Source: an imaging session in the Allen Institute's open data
# A motor cortex neuron that burst after its reward, while many others fell quiet

A thirsty mouse could earn water by activating one neuron in its motor cortex. Over 23 minutes its success rate rose from 21% to 42%, yet the neuron did not become more active. The rule had been made easier, until measurement noise gave every trial a head start. The neuron could produce very large bursts, but most came after the water had arrived, when they earned nothing.

The surrounding cells were far from indifferent to the task. More than half of those sampled fell to their quiet baselines while the mouse drank. Rewards also changed how the circuit entered the next trial, and in one cell the effect seemed to outlast that trial. In this session, superficial motor cortex responded strongly to drinking, but the chosen neuron showed no sign of learning.

## The circuit and the experiment

Excitatory neurons in layer 2/3 of motor cortex combine input from sensory cortex, frontal cortex and thalamus. They excite one another, recruit local inhibition and drive the deeper cells that send out movement commands. A brain-computer interface tests how flexible this layer is by making reward depend on a single cell, the conditioned neuron. In a study of this task, mice improved within minutes. The conditioned neuron's activity rose 2.2-fold by trial 40, while most neighbours changed little (Daie and colleagues, 2026, bioRxiv preprint).

Here, 27 hand-picked cells were imaged about 19 times a second, 125 µm deep in the primary motor cortex of an eight-month-old female mouse. Her excitatory neurons carried the slow calcium indicator GCaMP6s, which brightens when a cell fires. Activity is given as percent above each cell's quiet baseline, so 100% means a doubling of brightness. Three and a half minutes of rest, and then a further minute, were recorded before the task.

Each trial began with the water spout being reset to its far position and a tone sounding. The spout stepped closer when the conditioned neuron's brightness exceeded a threshold. Eleven steps within ten seconds brought it to the mouth, where a lick released the water. The mouse completed 93 trials and earned 24 rewards. Her earlier training is not documented, but she typically licked within 0.1 s of the spout's arrival.

One feature departs from the standard task. A deliberate pulse of blue light, typically 2.4 s long, followed every trial, whether rewarded or missed. The cells could not be seen during it, so only the first two seconds of drinking were visible. The surgical record lists two injections without naming their contents, so whether the light acted on a light-sensitive protein is unknown.

## The conditioned neuron did not improve

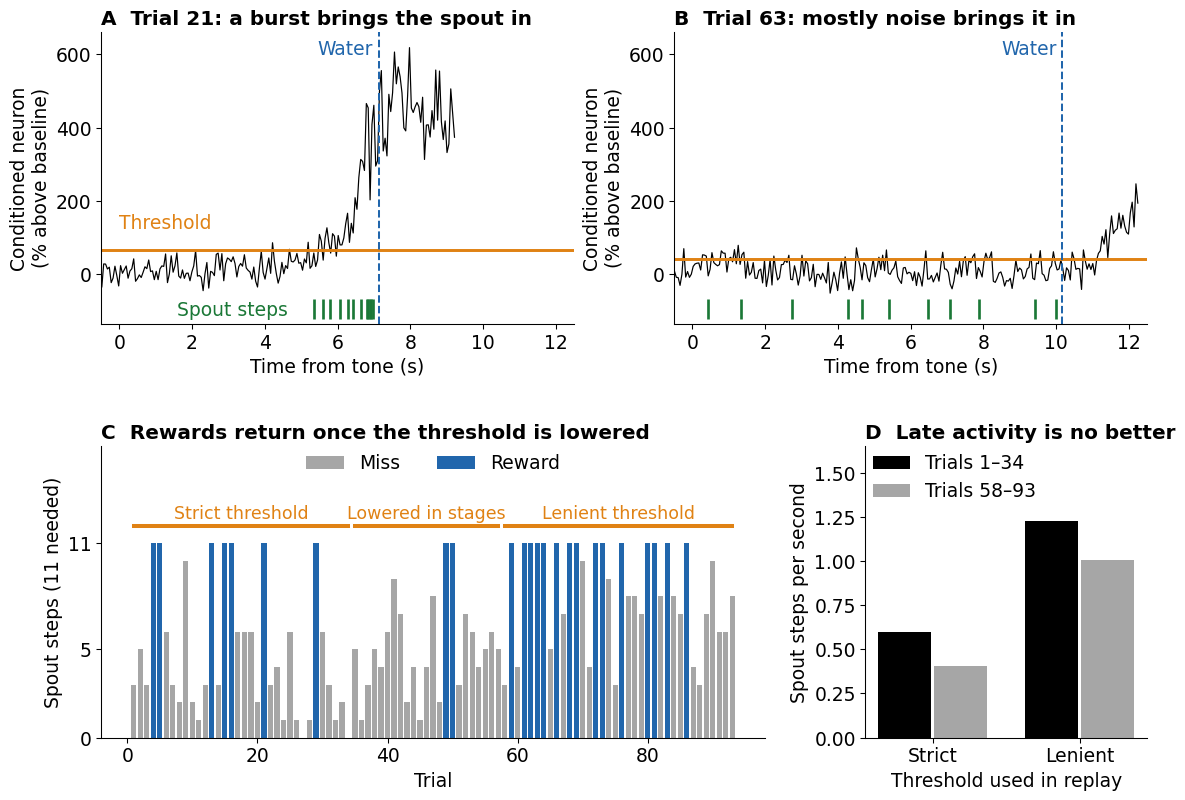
The conditioned neuron earned 7 rewards in the first 34 trials (21%). For those trials the threshold stood about 67% above its baseline. A run of 19 misses began at trial 30, and between trials 35 and 58 the threshold was lowered five times, ending about 44% above baseline. The last 36 trials then brought 15 rewards (42%; panel C), a gain that was itself statistically marginal (p = 0.07).

The cell behaved almost identically in the two periods. While it controlled the spout, it averaged 18% above baseline early and 15% late. It spent 7.7% of that time more than 50% above baseline early, and 7.3% late.

Replaying its recorded activity through a model of the spout gives the same answer (panel D). The model follows the real step counts well (correlation 0.92), though it undercounts rewards. Under the lenient threshold, the early activity would have won about 15 of 34 trials, close to the real late performance. Under the strict threshold, late activity would have moved the spout no faster than early activity: 0.40 against 0.60 steps per second, a difference within trial-to-trial scatter. Both comparisons allow for a slow dimming of the cell by about a tenth. The easier rule is enough to explain the whole gain.

The easier rule also weakened the link between the cell and the spout. Even a quiet cell's measured brightness flickers from one image to the next. This flicker crossed the strict threshold in 1.6% of quiet images and the lenient one in 8.1%. The share of spout steps made with little surrounding activity (under 30% across the neighbouring second) rose from 32% to 59%. All seven early rewards followed at least a half-second doubling of the cell's brightness. Only 6 of the 17 later rewards did. Panels A and B show the two extremes.

Noise was rarely enough to win, however. Under the lenient threshold, ten quiet seconds supplied about five of the eleven steps. The cell still averaged 50% above baseline in rewarded trials, against 9% in misses, and only a third of the steps in rewarded trials came with little activity. Rewards therefore still marked real activity, but smaller events now sufficed. That may have removed the pressure to improve, although the cell had not improved under the strict rule either.

## Its strongest activity came after the water

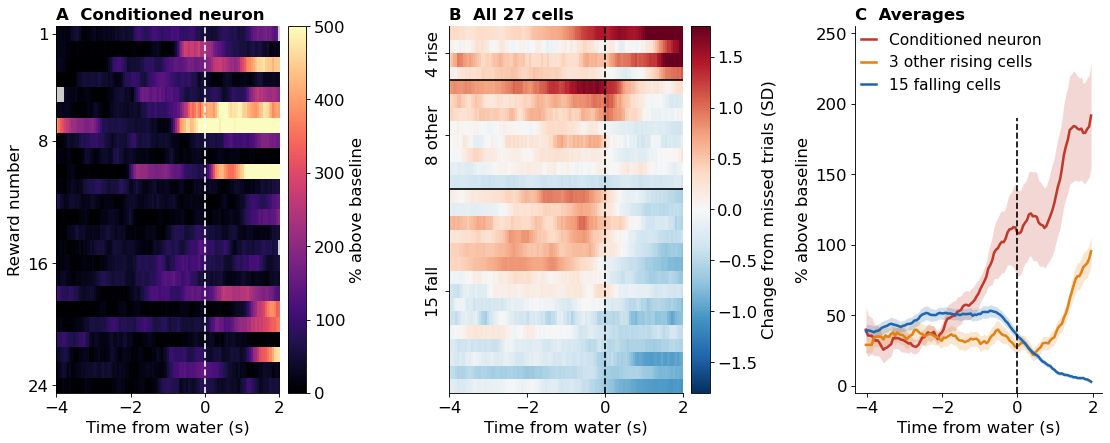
In the 1.5 s before water, the conditioned neuron averaged 83% above baseline. Some rise there is guaranteed, because its activity is what brought the spout. Yet one to two seconds into drinking it averaged 172%, compared with 11% at matching times in missed trials. A few very large bursts inflate these means, and the medians were 81% before and 115% after. The cell was brighter after the water than before on 15 of the 24 rewards, or on about half once the indicator's slow fading is allowed for.

Daie and colleagues attribute the extra activity after reward to the lingering of the activity that earned it. That cannot be the whole explanation here. On several trials the cell was nearly quiet when water arrived and began a fresh burst about a second later (panel A). A fading calcium signal cannot do that.

Across the task, 16 bursts carried the cell more than 200% above baseline, for 30 s in all. Eight crossed that level in the first two seconds of drinking, which made up only 5% of the usable recording. Four came in the pauses between trials. Only four came while the cell controlled the spout, although those periods made up 76% of the recording, and all four won water. Bursts between trials delayed the next chance of a reward, because each trial waited for the cell to quieten. The longest such pause lasted almost 12 s.

The cell was not a pure reward detector. It also burst during rest, reaching 350%. Twice it produced very large bursts in the pause after a miss, and the session's two fastest rewards followed. A plausible guess is that its strongest input accompanies some action that is common during drinking, such as swallowing or shifting posture. If so, the mouse's surest way to activate the cell became available mainly after she had already succeeded.

## Drinking quietened more than half of the cells

While the conditioned neuron rose, 15 of the 27 cells (56%) fell significantly below their level in missed trials (panel B above). They averaged 6% above baseline during the second second of drinking, against 42% at matching times without reward. The group fell on all 24 rewards.

The decline began about half a second before the water, as the spout came within reach, and was almost complete 1.5 s after it (panel C). Because the indicator fades slowly, firing probably dropped faster than this.

Only four cells, including the conditioned neuron, were significantly more active at this stage of drinking. The other three reached 60–73% on average, and their main rise came about a second after the water. Licking was at its fastest straight away, at nine to ten licks per second. These cells therefore do not simply follow the tongue.

A shift of the brain out of focus could mimic the fall, but it is an unlikely cause here. The 15 cells settled at their own quiet baselines while others brightened. They fell just as far, to 7%, on the ten rewards when the brain was displaced by less than about a micrometre. Fourteen cells still fell after allowance for shared background light.

Nor does simply keeping still seem to explain it. The same cells averaged 40% in the stretches of missed trials when the brain was steadiest, and 29% at rest. Drinking thus appears to be a distinct state for this circuit. One guess is that the cells lose an excitatory input tied to waiting and trying for water. Active suppression by local inhibitory neurons would look the same in these data, and inhibitory cells were not recorded.

## Before reward, the neuron rose with a group linked to movement

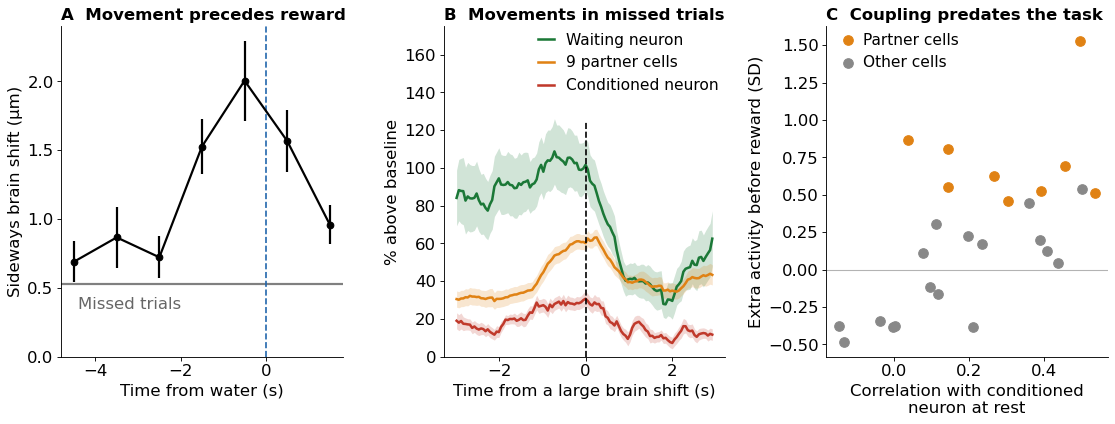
The conditioned neuron did not rise alone. Nine of the other 26 cells were significantly more active in the 1.5 s before reward than at matching times in missed trials, and a few were less active. The nine are called partner cells here.

The mouse seems to have been moving at these moments. No video or pupil record was available, but movements of the body and jaw jostle the brain, and the microscope tracked this about once a second. Sideways displacement averaged 1.9 µm just before reward, compared with 0.5 µm in missed trials and 0.3 µm at rest (panel A).

The same cells followed movement when no reward came. Within missed trials, about half of the cells, including the conditioned neuron, rose with displacement, and up to three fell. Each relationship was weak, with rank correlations below 0.3. But the cells that followed movement most closely were those that rose most before reward (rank correlation across cells 0.76). Around large shifts in missed trials, the partners doubled their activity, from 28% to 60%. The conditioned neuron went from 11% to 28% (panel B).

This grouping was present before the task began. The more closely a cell had fluctuated with the conditioned neuron at rest, the more it rose before reward (rank correlation 0.56; panel C), and the separate minute of rest agreed. Coupling to the sampled population as a whole predicted the rise equally well (0.58), so the partners need not be wired specially to the conditioned neuron. That neuron was also weakly linked to brain displacement at rest, when it had no spout to move (correlation about 0.2).

Movement-related activity is widespread in the mouse brain and is especially strong in motor regions (Wang and colleagues, 2025, Nature Neuroscience). The simplest reading is that a shared movement signal lifted the whole group and sometimes carried the conditioned neuron over threshold. Movement was not sufficient, however. Shifts above 1.5 µm occurred in 20 of 24 rewarded trials but also in 32 of 69 misses. The approaching spout may itself have provoked movement, including early licks. Motion artefacts and light from surrounding nerve fibres could also contribute to the smaller signals.

## The busiest cell fired while the mouse waited

The most active cell during the task behaved differently from the partners. This waiting neuron averaged 39% above baseline at rest, but about 120% during missed trials. It stayed active up to a large brain shift, then dropped from 100% to 36% within one to two seconds, even though no water came (panel B above). During drinking it fell to 7%.

Water is therefore not needed to quieten this cell, and part of its fall at reward may follow from the movement just before. That does not explain the 15 falling cells as a group, which only returned to their usual level after unrewarded shifts. The waiting neuron might support a held posture, or small movements too slight to shift the brain. Either would be interrupted by a large movement or a drink.

## Rewards left traces lasting seconds to tens of seconds

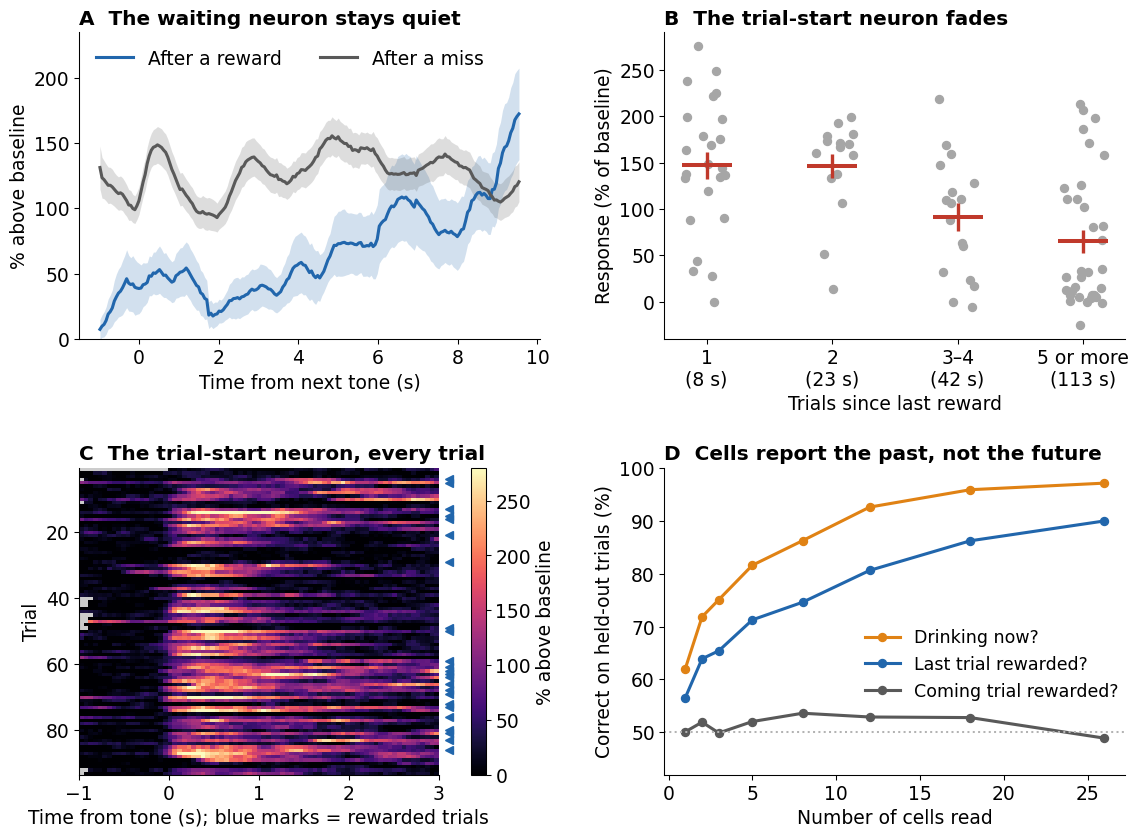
The waiting neuron did not resume when drinking ended. The next trial typically began 8 s after the water, with the blue light in between. Around that tone the cell stood at 38% after a reward and 124% after a miss. It recovered only six to nine seconds into the trial, roughly 15 s after the water (panel A).

Leftover calcium cannot explain a signal that stays low. Continued licking at the spout is also unlikely. On the 20 of these 24 trials with no lick near the tone, the cell was still at only 45%. Other cells shifted the opposite way, and one partner cell stood at 74% after a reward against about 17% after a miss. By the second trial after a reward, both cells were back to their usual levels.

A different cell seemed to be affected for longer. Trial onset raised the signal in 22 cells, mostly by small amounts that could include background light. One trial-start neuron responded more than three times as strongly as any other, with an average jump of 103%. Its rise began within 0.2 s of the spout's reset and no later than the tone, so the retreating spout is the likelier trigger.

That response varied with how recently the mouse had been paid (panels B and C). It was 147% on the first trial after a reward and 146% on the second, some 23 s after the water. It fell to 91% on the third and fourth trials, and to 65% thereafter. Much of the decline came from outright failures. The cell gave a clear response, above 50%, on 34 of 39 trials within two of a reward, but on only 14 of 33 trials five or more after one.

The spout travels farther back after a reward, which could make a stronger stimulus. Yet the decline remained among trials that all followed a miss (rank correlation −0.34, p = 0.03). It also survived allowance for spout travel, brain movement, pause length and time in the session, though narrowly (p = 0.04). This is one cell, singled out after the fact, and the result needs repeating.

Mice are known to drift between engaged and disengaged states that track arousal and movement (Hulsey and colleagues, 2024, Cell Reports). A reasonable guess is that each reward renewed the mouse's readiness to react to the next trial, perhaps through neuromodulatory input. These traces may reflect lingering arousal, posture or mouth movements rather than any memory held in motor cortex.

## The population reported the last outcome but not the next

Drinking could be read from many cells (panel D above). With the conditioned neuron left out, one randomly chosen cell distinguished drinking from unrewarded waiting with 62% accuracy on held-out trials, where guessing gives 50%. Five cells reached 82%, twelve reached 93%, and all 26 reached 97%. They could be signalling the water or the act of drinking it.

In the two seconds around the tone, the same 26 cells revealed whether the previous trial had been rewarded with 90% accuracy, and twelve gave 81%. The full set reached 83% even before the spout began to retreat. Shuffled outcomes rarely exceeded 62%. In trials that went on to be missed, the previous outcome was still readable four to six seconds in (72%), but not by seven to nine seconds (54%).

That same activity around the tone said nothing detectable about whether the coming trial would succeed (49%), although 24 rewards could reveal only a strong signal. The trial-start neuron responded equally on eventual rewards and misses, at 105% and 103%. Under the lenient threshold, the mouse succeeded on 40% of trials after a reward and 43% after a miss. Reward changed the circuit's state, but the changed state did not measurably improve the odds of another.

## What remains open

Daie and colleagues propose that learning in this task reroutes activity present before a trial towards the cells that control the conditioned neuron. This circuit had activity before the trial, shaped by reward, and it had cells that rose together with the conditioned neuron. Connections were not measured, but that neuron's activity did not grow.

One session cannot say why. Rewards were scarce, the later ones asked less of the cell, and it may have been hard to recruit before drinking. The blue light is a further candidate. It left no sign of broad excitation or lasting silence. After misses, mean activity was 36% just before the light and 29% just after, a drop that the end of the trial could also explain. But a light that interfered with synaptic change might leave ordinary activity intact, and there were no trials without it. This session should therefore not be taken as showing how an unperturbed motor cortex learns.

